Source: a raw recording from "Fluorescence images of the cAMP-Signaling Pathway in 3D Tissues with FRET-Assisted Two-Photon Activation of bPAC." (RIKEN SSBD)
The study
The authors fuse the light-activated adenylyl cyclase bPAC to mTFP1, which absorbs two-photon light and passes the energy to bPAC (2pabPAC), so that cAMP production can be aimed at chosen cells in 3D tissue. PKA activity is read with the FRET sensor Booster-PKA.

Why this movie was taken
It is one of several control recordings of live MDCK (dog kidney) cysts with the sensor but without 2pabPAC, for comparison with cysts that carry it. Left: sensor brightness (grey). Right: smoothed acceptor/donor ratio over the baseline median, shaded by brightness, from blue (0.80) through cyan, green and yellow to red (1.35 or more); higher means more PKA activity. Channel identity is inferred. Two-photon imaging at 1040 nm, mean of 5 central planes 2 µm apart, 0.166 µm/pixel, every 20 s: 5 baseline frames (0-80 s), 20 after local two-photon stimulation (138-518 s), 10 after whole-field one-photon light (563-743 s). One black frame marks each pause, when light was presumably given; targets and doses are unknown. Motion and bleaching are uncorrected, so bleaching can shift the ratio slowly.

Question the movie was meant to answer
Without 2pabPAC, does the PKA sensor ratio change after local two-photon or whole-field light, and if so where and when?

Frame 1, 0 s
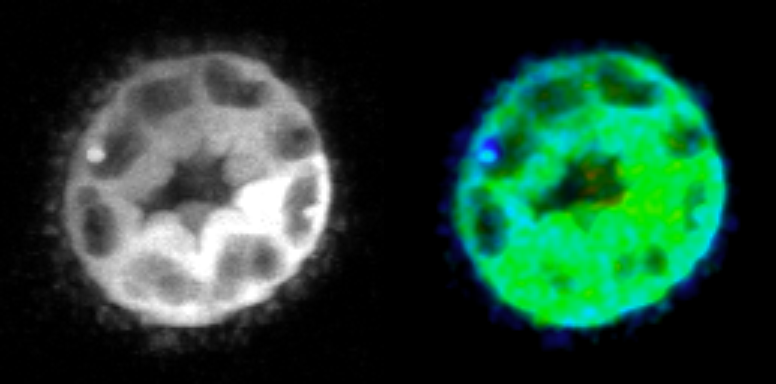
The system is an MDCK cyst, a closed single layer of kidney epithelial cells with apical faces toward a small fluid-filled lumen and basal faces outward. In such cells, Gs-coupled receptors normally drive adenylyl cyclase; the resulting cAMP frees PKA catalytic subunits, and in MDCK cysts raised cAMP is known to promote CFTR-dependent chloride and fluid secretion into the lumen [PMC3594167]. Booster-PKA reports the balance between PKA and phosphatases: when phosphorylated, its FRET ratio rises [PMC8522238]. These cells lack 2pabPAC, so light has no engineered route to cAMP, and the experiment asks whether illumination alone moves PKA activity or the sensor.

At 0 s the cyst is intact. The sensor fills the cytoplasm and leaves the nuclei dark, consistent with the nuclear export signal suggested by "NES" in the file name. Apical domes bulge into the lumen. Neighbouring cells express very different amounts of sensor, yet most have ratios close to baseline, so expression level has little general effect on the readout. The exception is the brightest cell, whose apical cytoplasm reads about 0.05 higher than its neighbours; whether that is higher basal PKA activity is unknown. One basal spot, bright but low in ratio, is probably aggregated or degraded sensor rather than local PKA inhibition. The lumen's raised ratio comes from very little signal and cannot be read as PKA activity.

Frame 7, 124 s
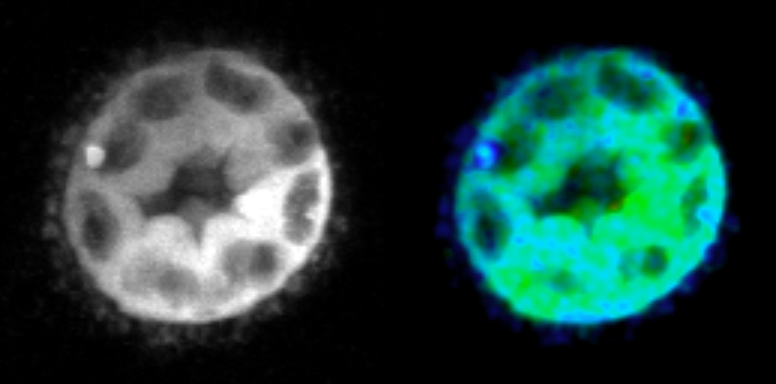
The cyst's cells show no sign of switching on PKA across the first illumination pause, which falls just before this frame (about 138 s on the acquisition schedule). No cell or group of neighbours rises in ratio, as expected without 2pabPAC. In sibling cysts that carry 2pabPAC, targeted cells already stand out by 0.1-0.2 in the first frame after the pause, so a response of that kind should be visible here; only a slower one remains open.

Instead, Booster-PKA's ratio drifts down through the epithelium, from about 1.01 to 0.965. The decline starts during baseline, before any stimulus. The pause spans nearly three imaging intervals, yet the ratio and the sensor's brightness each fall across it by only about one frame's step. The loss therefore follows the number of images taken rather than time, which points to bleaching by the imaging light, probably stronger in the acceptor, rather than PKA activity settling against phosphatases. The brightest cell beside the lumen stays higher than its neighbours, as it was at the start, so this is not a new response.

Apical domes and lumen keep their shape, with no visible swelling or shrinkage, and the sensor remains outside the nuclei.

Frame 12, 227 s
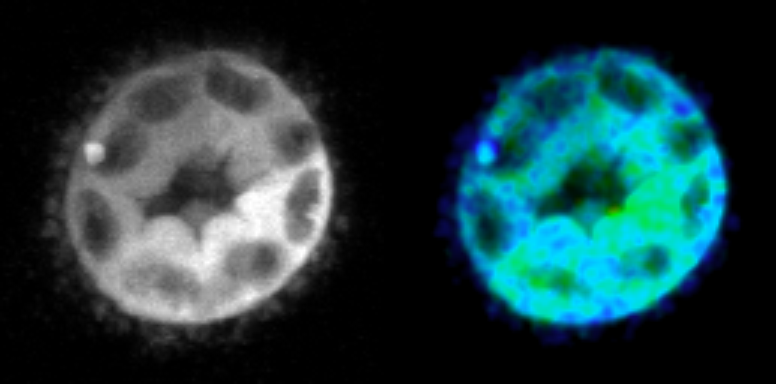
The cyst still makes no detectable PKA response about 100 s after the first post-stimulus frame, so the slow response left open earlier now looks unlikely. In neurons, bPAC raises cAMP within seconds and a related cyclase drives Booster-PKA to its peak in about two minutes [PMC8522238]. Here no cell rises, and no higher ratio spreads from one cell to its neighbours.

Instead, the ratio keeps sinking in small steps throughout the epithelium, to about 0.93, with no source cell or front. The brightest cell beside the lumen falls too but keeps its lead of about 0.05 over its neighbours, as if the whole scale were shifting. Sensor signal has meanwhile dimmed in every cell, by about 15% since the start, which shows fluorophore being lost and strengthens the case for bleaching, with the falling ratio suggesting the acceptor goes faster. Part of the ratio change could still be a cyst-wide fall in basal PKA activity, since the ratio alone cannot separate the two.

Apical domes and lumen hold their shape, so there is no visible sign of fluid secretion.

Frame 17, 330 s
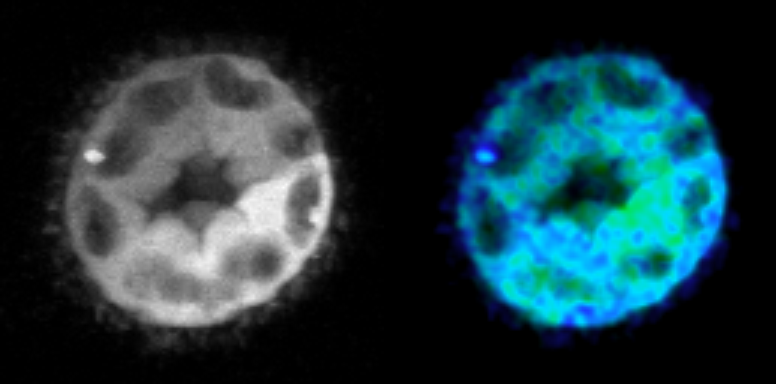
The cyst remains without a PKA response more than three minutes after the local stimulus. In sibling cysts with 2pabPAC the targeted cells' response has largely faded by this delay, so this stretch tests for a late or slowly building activation; none appears in any cell.

The sensor's ratio keeps slipping across the epithelium, in strongly and weakly expressing cells alike, but more slowly: it loses about 0.015 here, against about 0.04 over the previous interval of the same length. The higher-ratio area, which earlier extended from the brightest cell into its neighbour's apical dome, is now mostly confined to the brightest cell. That retreat probably reflects both cells falling together, with the neighbour dropping first into the lower range, rather than PKA being switched off from one cell to the next. Sensor brightness goes on falling at nearly its former pace, so fluorophore is still being lost while the ratio begins to level. An early, easily bleached share of the acceptor could explain this, as could a modest contribution from PKA settling against phosphatases.

The epithelium stays intact, with stable apical domes, an unchanged lumen and sensor still excluded from nuclei, so light exposure so far has caused no visible damage or swelling.

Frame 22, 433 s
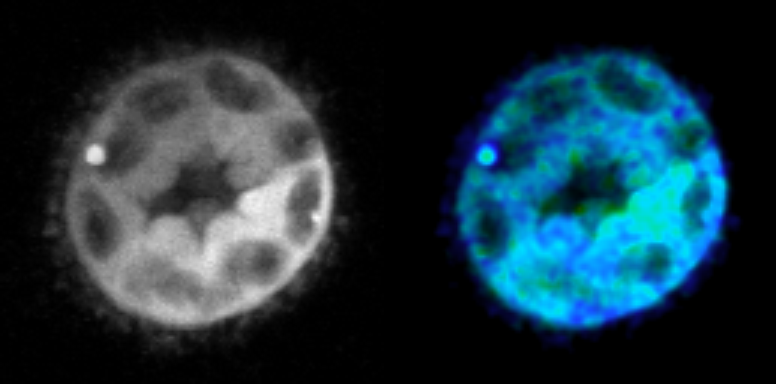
The cyst's cells still show no PKA activation about five minutes after the local stimulus. No cell's ratio rises and stays up, so the effect of this stimulus without the cyclase remains undetectable.

Booster-PKA's ratio sinks only a little further, from about 0.91 to 0.90, and the decline is now clearly levelling off. The brightest cell has slipped with the rest but still reads several hundredths above the apical domes along the lumen, so the order among cells is preserved, as a shared change in the sensor would predict. Sensor brightness, now about a quarter below its starting level, keeps falling. Bleaching at one constant rate would not make the ratio level off while the signal still fades, so either a faster-bleaching share of the acceptor is running out or a small settling of basal PKA activity adds to it.

The bright basal spot changes outline between frames but neither dims with the surrounding cytoplasm nor follows its falling ratio. It began lower in ratio than the cytoplasm and now matches it, mainly because the cytoplasm has come down. That separates its sensor from the freely diffusing pool, and its ratio says little about PKA. Lumen and apical domes are unchanged, with no sign of secretion.

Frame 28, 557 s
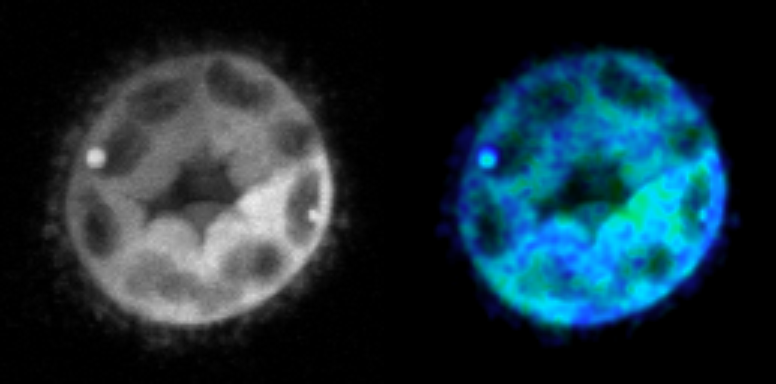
The cyst has now probably received the whole-field light, during the pause just before this frame (about 563 s on the acquisition schedule), and its cells show no PKA activation. With every cell presumably exposed, active bPAC should raise cAMP throughout the epithelium, and in sibling cysts with 2pabPAC the ratio jumps by roughly 0.17-0.29 in the first frame after this pause. Here it rises by less than 0.01, spread thinly over the epithelium and little more than the scatter between frames. The local-stimulus period has meanwhile ended without a detectable PKA rise.

The tiny uptick is not obviously PKA: other cysts without 2pabPAC show an even smaller one at the same pause, so partial recovery of fluorophores during the break from imaging is a likelier guess. It roughly cancels the slight fall that came before, leaving the ratio close to 0.90 across the interval. Sensor brightness falls across the pause by no more than one ordinary frame's step, so the light caused no obvious extra bleaching. The brightest cell keeps higher-ratio patches near its apical side, which come and go without growing into a response.

A faint apical bulge within the lumen varies in breadth from frame to frame, while lumen and cyst size are steady, so there is no sign of secretion.

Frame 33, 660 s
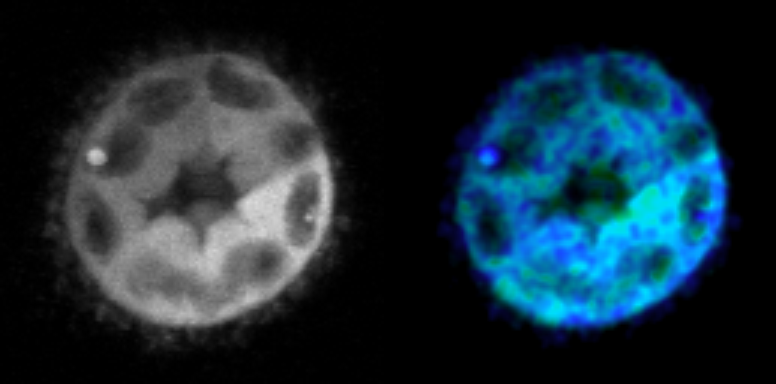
The cyst's cells still make no PKA response about 100 s after the presumed whole-field light. If light had raised cAMP in every cell, Booster-PKA should still be phosphorylated across the epithelium: in sibling cysts with 2pabPAC the ratio remains clearly raised at this delay. Instead, no cell shows a sustained ratio rise, and the higher-ratio patch at the brightest cell's apical side only flickers.

The slight uptick at the pause has been lost again, and the ratio resumes its slow decline, from about 0.90 to 0.89, by no more than the flicker between frames in most cells. Sensor brightness continues to fall steadily, so imaging is still destroying fluorophore even though the ratio has nearly levelled.

The lumen and cyst outline hold their size, so there is no fluid secretion to see. In the brightest cell, a fold of cytoplasm that indented the basal side of the nucleus now appears as a small separate bright point over the nucleus, perhaps because the section cuts the fold differently; the rest of that nucleus stays dark. The epithelium shows no visible light damage.

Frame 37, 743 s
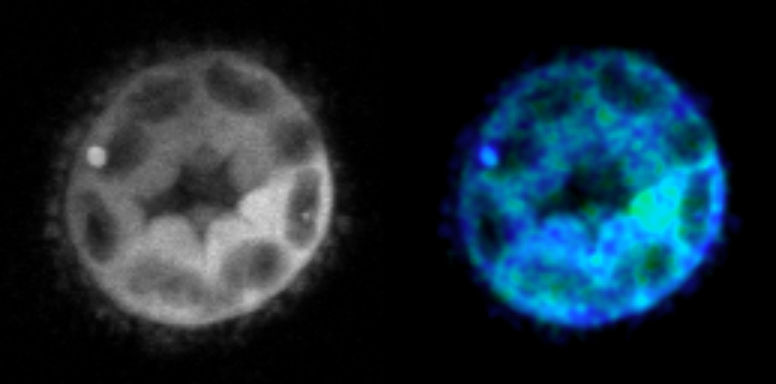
The cyst reaches the end of the recording, about three minutes after the presumed whole-field light, with no detectable PKA activation. Without 2pabPAC, neither illumination visibly engages the pathway: no ratio rise is shared by the epithelium or spreads between neighbours over this last stretch. The brightest cell's apical patch persists within its usual flicker; this cell has led since baseline, and one cell's fluctuation is not a light response.

The ratio is now almost flat, near 0.89, while sensor brightness has dropped to a little under two thirds of its starting level. The overall decline is best explained by bleaching under the imaging light, probably faster in the acceptor; a small fall in basal PKA activity could contribute, and a very small activation could hide beneath it. No cAMP-raising drug is evident, so this cyst's own sensor is not shown to respond, but sibling cysts with 2pabPAC, imaged with the same sensor, give large and immediate rises.

Lumen and cyst outline are unchanged, so no secretion is visible.

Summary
An MDCK cyst is a closed epithelium around a lumen. In such cells, cAMP normally frees PKA catalytic subunits and can drive chloride and fluid secretion. Booster-PKA reports the balance between PKA and phosphatases, but these cells lack 2pabPAC, the engineered light-to-cAMP step.

At 0 s, cells with very different sensor levels share similar ratios near baseline, with the brightest cell slightly higher. The ratio starts falling during baseline (1.01 to 0.97 by 83 s) and continues across the local-stimulus pause (before 124 s by label, about 138 s on the schedule). It reaches 0.93 at 227 s and 0.90 at 433 s, slowing from about 227 s onward, then stays between 0.90 and 0.89 from 557 to 743 s, after the presumed whole-field light. Sensor brightness falls throughout, by about 37% in all. The brightest cell falls too but keeps its lead. No rise spreads between cells. Nuclei stay largely dark, and the cyst outline and lumen area stay stable, so neither secretion nor light damage is visible. Bleaching under the imaging light, probably faster in the acceptor, best explains the decline.

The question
Answered for this cyst within its sensitivity. Without 2pabPAC, the ratio shows no PKA-like rise after either stimulus, locally or throughout the cyst. After local two-photon light (124, 227 and 433 s) it only keeps drifting down, and no patch of cells rises by more than about 0.03. Across the whole-field pause (516 to 557 s) it ticks up by less than 0.01, then resumes its decline by 660 s; other controls show a still smaller uptick. In sibling cysts carrying 2pabPAC, the same sensor rises by about 0.1-0.2 in targeted cells and 0.17-0.29 cyst-wide, already in the first frame after the pause, and fades over minutes. A bPAC-sized response would therefore not have been missed in the pauses.

The ratio does change, but as a cyst-wide decline that begins before any stimulus. Across the first pause, nearly three imaging intervals long, ratio and brightness fall by only about one frame's step, and in all four controls examined the ratio follows the number of images more smoothly than elapsed time. The decline is thus tied to imaging rather than to either stimulus. A very small activation could still hide beneath it. Target and doses are unknown, and this cyst's own sensor was not tested with a cAMP-raising drug.

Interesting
1. The brightest cell keeps a ratio about 0.03-0.06 above its neighbours throughout. It may have higher basal PKA activity, or its very strong expression may alter the readout; among the other cells the ratio scarcely depends on brightness, which argues against a general background effect. Confidence is high for the difference, low for the cause. A PKA inhibitor, a phosphorylation-dead sensor and many cells matched for expression would test this.

2. The ratio levels off although brightness keeps falling. A fast-bleaching share of the acceptor may be used up early, or a small settling of basal PKA activity may add to the bleaching. Confidence is high for the levelling, low for the mechanism. Imaging at several intervals and laser powers with a phosphorylation-dead sensor would separate them.

3. A bright, compact basal body starts with a lower ratio than the cytoplasm (0.92 against 0.98), matches it by about 433 s and is lower again at the end. It hardly dims until after 516 s, while the nearby cytoplasm loses about a quarter of its signal. It may be a lysosome or aggregate holding cleaved or altered sensor, rather than a site of low PKA activity. Confidence is high that it differs from cytosolic sensor, low about its identity. Lysosome labelling and acceptor-only excitation would help.

